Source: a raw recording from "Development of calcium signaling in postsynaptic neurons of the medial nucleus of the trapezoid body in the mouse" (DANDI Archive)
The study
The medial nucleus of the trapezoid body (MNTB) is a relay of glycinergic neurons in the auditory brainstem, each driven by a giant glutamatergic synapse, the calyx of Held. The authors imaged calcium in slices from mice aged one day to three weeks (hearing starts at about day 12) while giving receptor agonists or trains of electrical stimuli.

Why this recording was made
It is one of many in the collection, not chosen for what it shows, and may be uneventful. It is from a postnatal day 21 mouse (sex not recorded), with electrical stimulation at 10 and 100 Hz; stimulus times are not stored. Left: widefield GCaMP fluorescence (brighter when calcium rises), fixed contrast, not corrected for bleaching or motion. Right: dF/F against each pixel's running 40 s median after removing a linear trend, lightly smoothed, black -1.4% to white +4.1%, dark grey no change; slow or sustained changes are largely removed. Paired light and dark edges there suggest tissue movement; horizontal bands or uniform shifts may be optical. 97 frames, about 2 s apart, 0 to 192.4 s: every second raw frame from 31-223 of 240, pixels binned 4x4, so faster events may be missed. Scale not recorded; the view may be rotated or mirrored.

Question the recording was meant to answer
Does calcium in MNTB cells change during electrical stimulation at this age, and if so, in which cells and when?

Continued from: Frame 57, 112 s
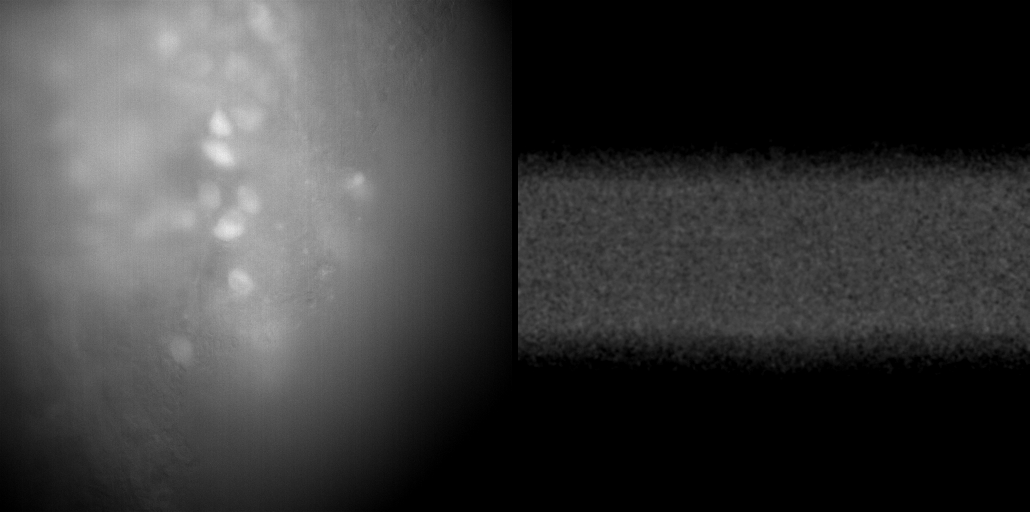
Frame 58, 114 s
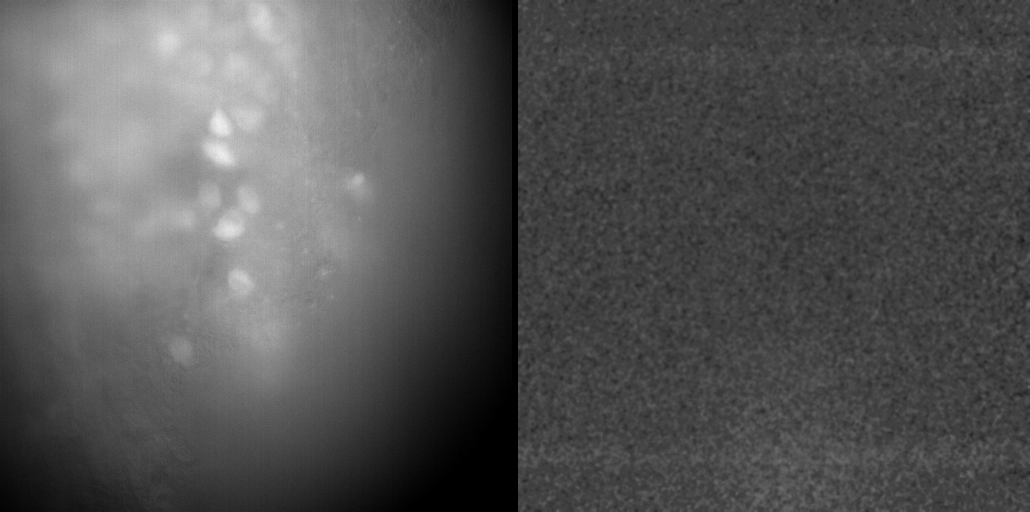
The MNTB principal neurons remain at the level of the tissue around them, and the whole column can be judged again. The outer zones recover from below -1.4% to near baseline within one sample, in cells and cell-free tissue alike, as an optical fluctuation would. None of the upper somata hidden at 112 s emerges elevated or with paired edges, so these cells hold no obvious calcium load and the slice is close to its baseline position. A small transient already cleared, or one that fell between samples, would still be missed.

The diffuse raised signal beyond the lower end of the column looks well under 1% in dF/F, but its fluorescence still stands at about nine-tenths of its peak above the level before 94 s. The running baseline is absorbing a change that has hardly declined. It still has no cell outline, so it does not point to recruited neurons; a slow calcium rise in deep tissue and a lasting change in background light or focus both remain possible.

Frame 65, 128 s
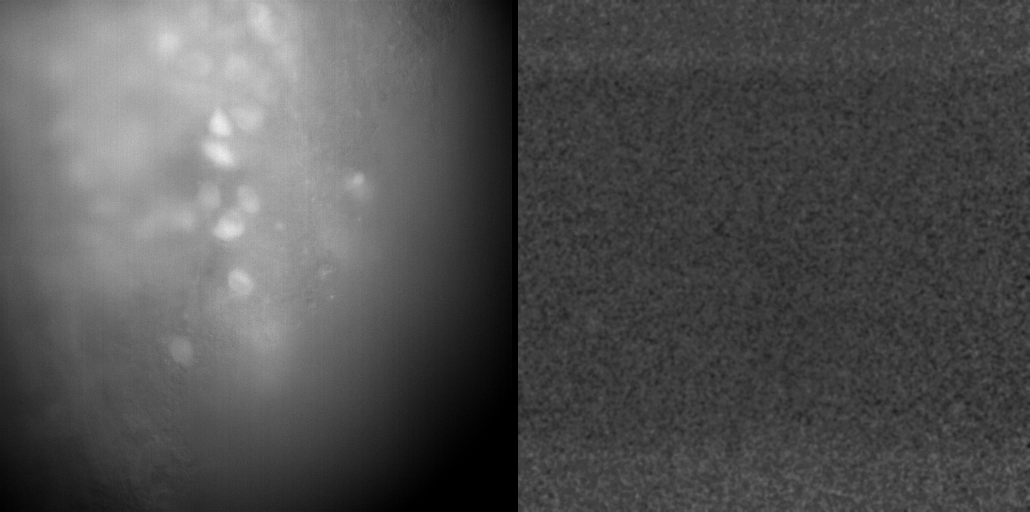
The MNTB principal neurons stay at the level of the tissue around them, with no soma rising as a whole cell and no paired edges, so the slice also holds still. This quiet stretch is one of the better tests for a retained calcium load, and none appears in the column. If a 100 Hz train was delivered here, any calcium it admitted was too small to detect, cleared between samples, or confined to unresolved cells.

The diffuse raised signal beyond the lower end of the column is no longer distinct in dF/F by 124-128 s, but only because the running baseline has caught up. In fluorescence it decays slowly and still holds about 70% of its peak at 128 s, never having taken a cell outline. So slow a decline is unlike clearance from a principal neuron after spikes; glia, neuropil, background light or focus remain the candidates.

The outer zones dip at 118 s and again at 124-126 s, falling below -1.4% at 126 s, then recover by 128 s across cells and cell-free tissue alike. The upper neurons uncovered at 128 s show no residual elevation, so this is again optical.

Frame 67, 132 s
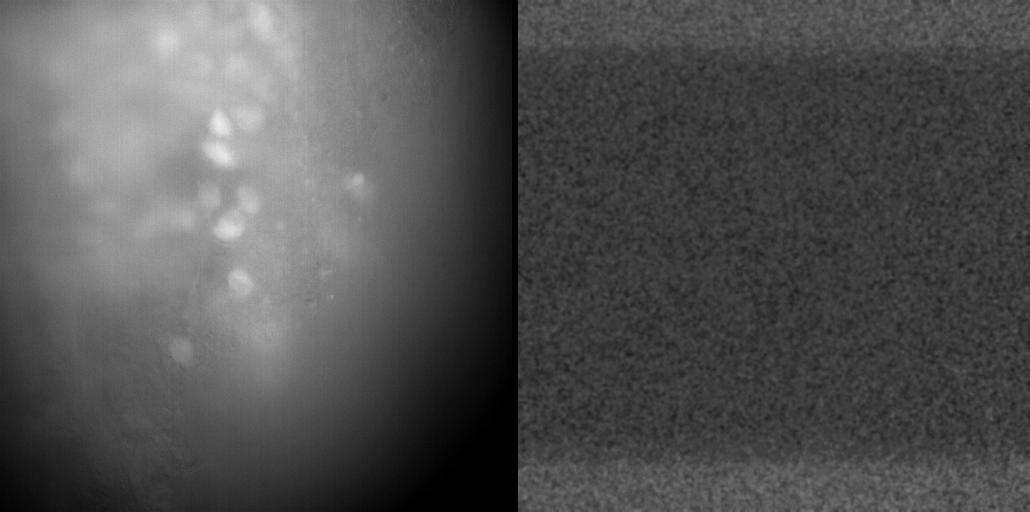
The MNTB principal neurons show no calcium response over this interval, and no soma separates from its surroundings as a whole cell or as paired edges. At 130 s the outer zones drop below -1.4% across cells and cell-free tissue, hiding the upper neurons, but the lower bright somata and the cell below them stay in view and match the tissue around them.

By 132 s the drop has gone within one sample, leaving strips less than 1% bright along the top and bottom margins that cross the topmost somata and cell-free tissue alike. This is again optical. The close upper pair reappears at the level of its surroundings, so neither cell carries an obvious retained load, and the slice remains near its baseline position. The quiet stretch therefore continues; it still cannot tell an unstimulated nucleus from one whose small transients cleared between samples.

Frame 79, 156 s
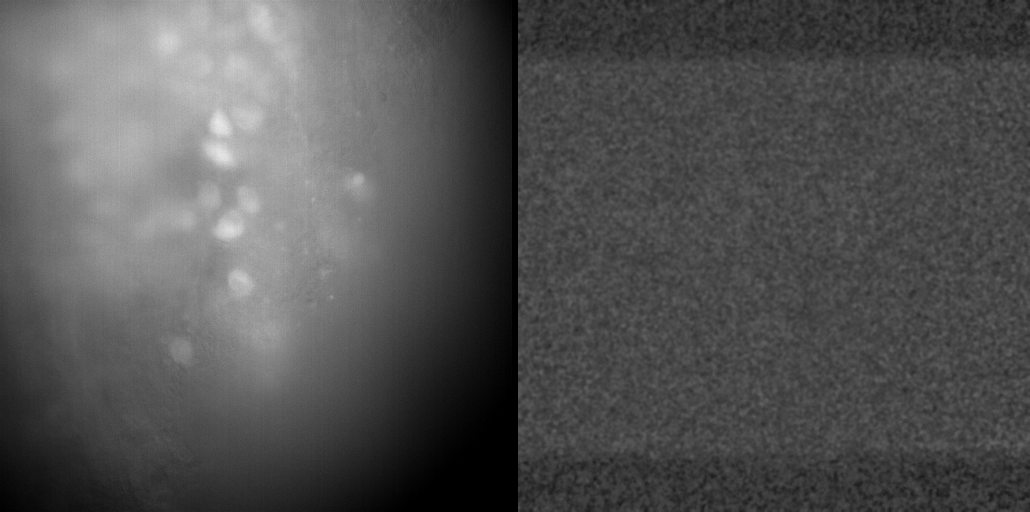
The tissue around the lowest bright soma of the column produces the best candidate so far for a local calcium rise. Absent at 132 s, a rounded patch appears at 134 s, peaks at 136 s at about 0.4% above its surroundings, is still clear at 138-140 s and sinks to a trace by 144-146 s. A rise within 2-4 s and a smooth decline over 8-10 s is the shape of calcium entering a cell and being cleared. Unlike the optical bands the patch is confined in both directions, and unlike slice movement it has no dark partner, while the slice holds still and the other somata stay level.

The patch is about twice as wide as that soma and centred roughly half a soma's width to one side, so it is not a clean response of that cell. It is probably a cell out of the focal plane, blurred by depth: a deeper neuron, or an astrocyte if glia express GCaMP, whose slow course would suit it. The small amplitude is expected when one blurred cell is diluted by light from the tissue above. One occurrence cannot be tied to the stimulus.

The remaining principal neurons show no whole-soma response through 156 s. The outer zones' swings, above baseline at 152 s and below at 156 s, remain optical.

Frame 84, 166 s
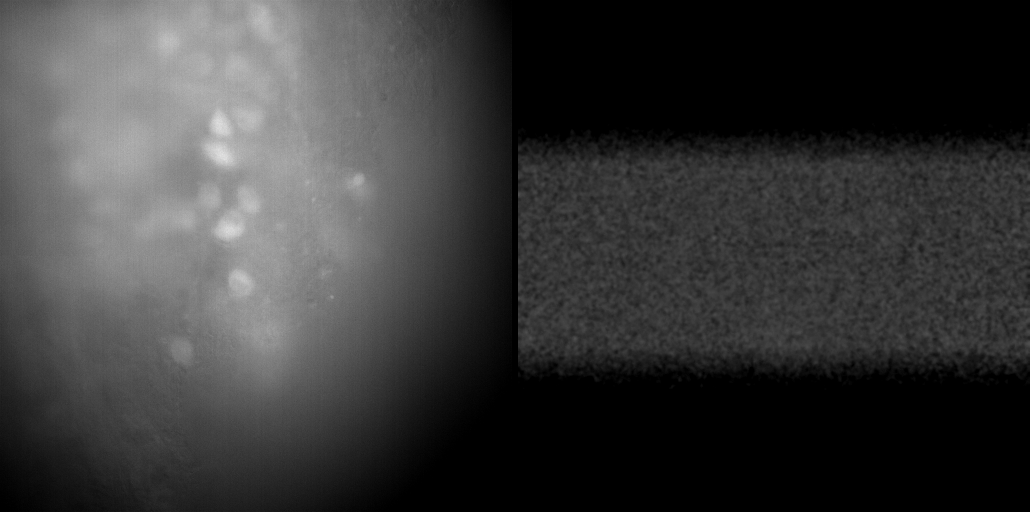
The MNTB principal neurons show no calcium response over this interval. From 158 to 164 s almost the whole column can be judged, and no soma rises as a whole cell or shows paired edges, so the slice is steady and no retained load is evident. The tissue around the lowest bright soma, where the rounded patch peaked at 136 s, stays level with its surroundings. That patch therefore remains a single, unrepeated candidate, and nothing here links it to recruited calyces.

At 166 s the outer zones fall below -1.4% within one sample, more extensively than at 156 s, and the raw fluorescence there dims over cells and cell-free tissue alike. Simultaneous calcium clearance with such straight limits is implausible, so this is optical. It hides the topmost somata and the upper of the close pair. The lower bright somata still in view match nearby tissue, though brief transients between samples could be missed.

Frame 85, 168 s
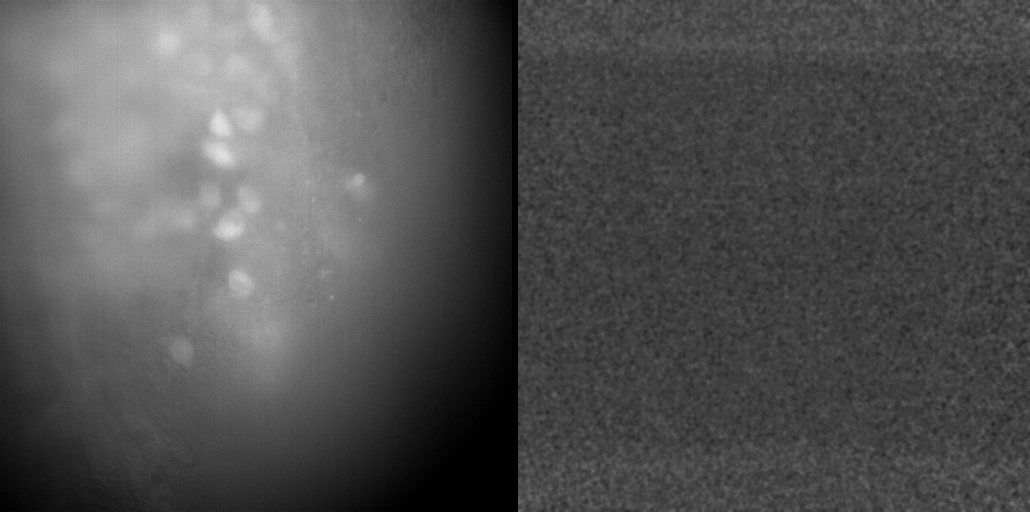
The MNTB principal neurons again show no detectable calcium response, and nearly the whole column can be judged. The outer zones recover from below -1.4% within one sample, in raw fluorescence as well as dF/F, over somata, neuropil and cell-free tissue alike. Calcium would not refill such different structures in step, so the reversal supports an optical cause for the dimming at 166 s.

The upper of the close pair, hidden at 166 s, returns at the level of its surroundings, as do the lower bright somata. None fills as a whole cell or shows paired edges, so no obvious calcium load is retained and the slice is still near its baseline position. Only the topmost somata lie under a faint strip, less than 1% bright, that also crosses cell-free tissue and could mask a very small response. A transient that rose and cleared between samples would also be missed.

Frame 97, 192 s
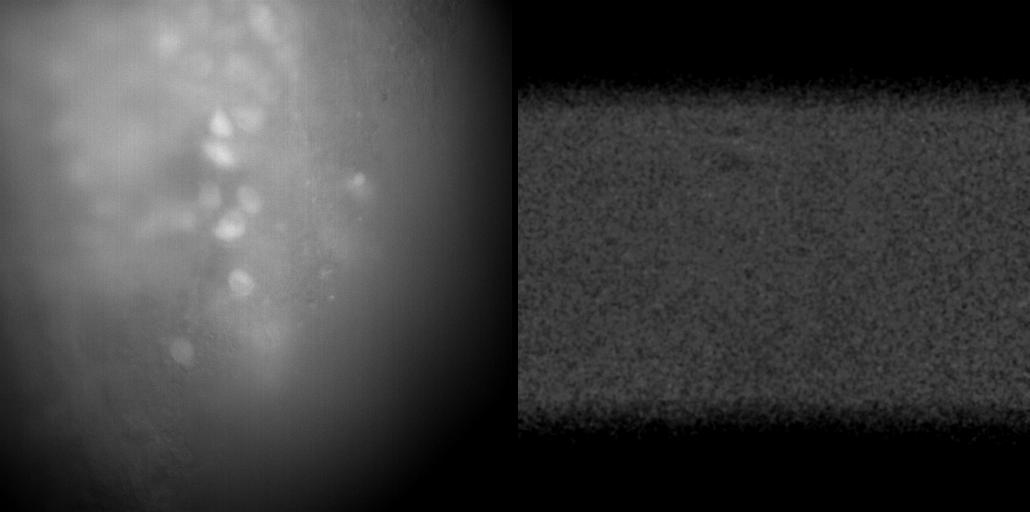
The MNTB principal neurons reach the end of the recording without a detectable calcium response. At the sampled moments when the outer zones return near baseline, most clearly 180 s, no soma in the column rises as a whole cell, and the lower bright somata match nearby tissue through 192 s. The close upper pair changes only at 190-192 s: dark patches toward their lower parts lie beside thin light streaks, suggesting very slight slice movement with continued fading rather than falling calcium. The outer zones' repeated swings, and the middle zone's slight rise at 190 s, cross cells and cell-free tissue alike and remain optical.

Across the recording, no recruited principal cell can be named, and the local patch that peaked at 136 s has not recurred. Short spikes, efficient clearance, failed axon recruitment or weak indicator sensitivity could each explain this. Without stimulus times and with 2 s sampling, the result argues against large, lasting loads in visible somata, not against brief calcium entry.

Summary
MNTB principal neurons are each driven by one calyx of Held. GCaMP should report the calcium that spikes and glutamate receptors admit, balanced against buffering and extrusion. In slices from three- to four-week-old mice their spikes last only about 0.25 ms at half height (PMC4987413), so each probably admits little calcium.

No principal neuron gave a secure whole-soma rise from 0 to 192 s. Slice movement explained most cell-shaped signals: paired edges at 0-4 s, reversed at 26-32 s, reversed again around 44-48 s, an upward jump at 64 s that lightened the lower bright soma, and faint edges at 190-192 s. Raw fluorescence fades by about 8% after 36 s across cells and cell-free tissue, and the somata end slightly lower, with several bright ones dimmer, consistent with bleaching, drift or defocus. Large swings in the outer zones crossed cells and cell-free tissue alike and were probably optical. Two signals resist that explanation: a rounded transient beside the lowest bright soma at 134-144 s, and a broad, slow rise beyond the column's lower end from 94 s.

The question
The movie answers this only partly. It shows no detectable, lasting calcium rise in any visible principal soma, so no responding cell or response time can be named. Once slice movement and the shared bands are allowed for, clear somata, including those under the bands, stay within about 0.2% of their surroundings. A test rise of 0.3%, equal to some 3-6% of a bright soma's own excess light, would have stood out if it lasted into a sample. The best evidence is the still stretch after 86 s. The apparent responses at 26-34 and 64-74 s are better explained by movement.

This is not evidence that stimulation failed to raise calcium. Stimulus times are missing, brief events could fall between samples, changes shared by a soma and its surroundings would not be separated, and the running baseline suppresses slow or sustained changes. A 50 Hz recording from the same animal is dominated by tissue movement, so it supplies no clear positive control.

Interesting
1. A rounded rise began beside the lowest bright soma at 134 s, peaked at 136 s at about 0.4%, and declined smoothly to a trace by 144-146 s, without a dark partner. It was twice a soma's width and centred to one side, so a cell below the focal plane is likely: a deeper neuron, or an astrocyte if glia express GCaMP. Confidence that it is biological is moderate; its link to the stimulus is unknown. Full-rate confocal or two-photon imaging with an astrocyte marker, repeated stimuli and glutamate-receptor block would test it.

2. Dim tissue beyond the column's lower end brightened from 94 s to about 1.4% by 104 s, relative to the tissue on either side, and decayed slowly, with about 70% left at 128 s and half near 150 s. The darkening before it and the apparent end by 128 s were made mainly by the running baseline. Slow neuropil or glial calcium is possible; so is a change in background light or focus. Two recordings with the same frame timing, one from this animal, show tissue shifts at about 90-98 s, so a scheduled event then, perhaps a stimulus, is a guess worth checking against the protocol. A calcium-independent reference channel and unstimulated recordings would help decide.

3. A few somata stay much brighter than their neighbours throughout, without visible responses. They may express more indicator, lie nearer focus, or hold high resting calcium because of injury. The difference is clear; its cause is not. A co-expressed calcium-insensitive protein, ratiometric calcium imaging and patch recording could separate these.

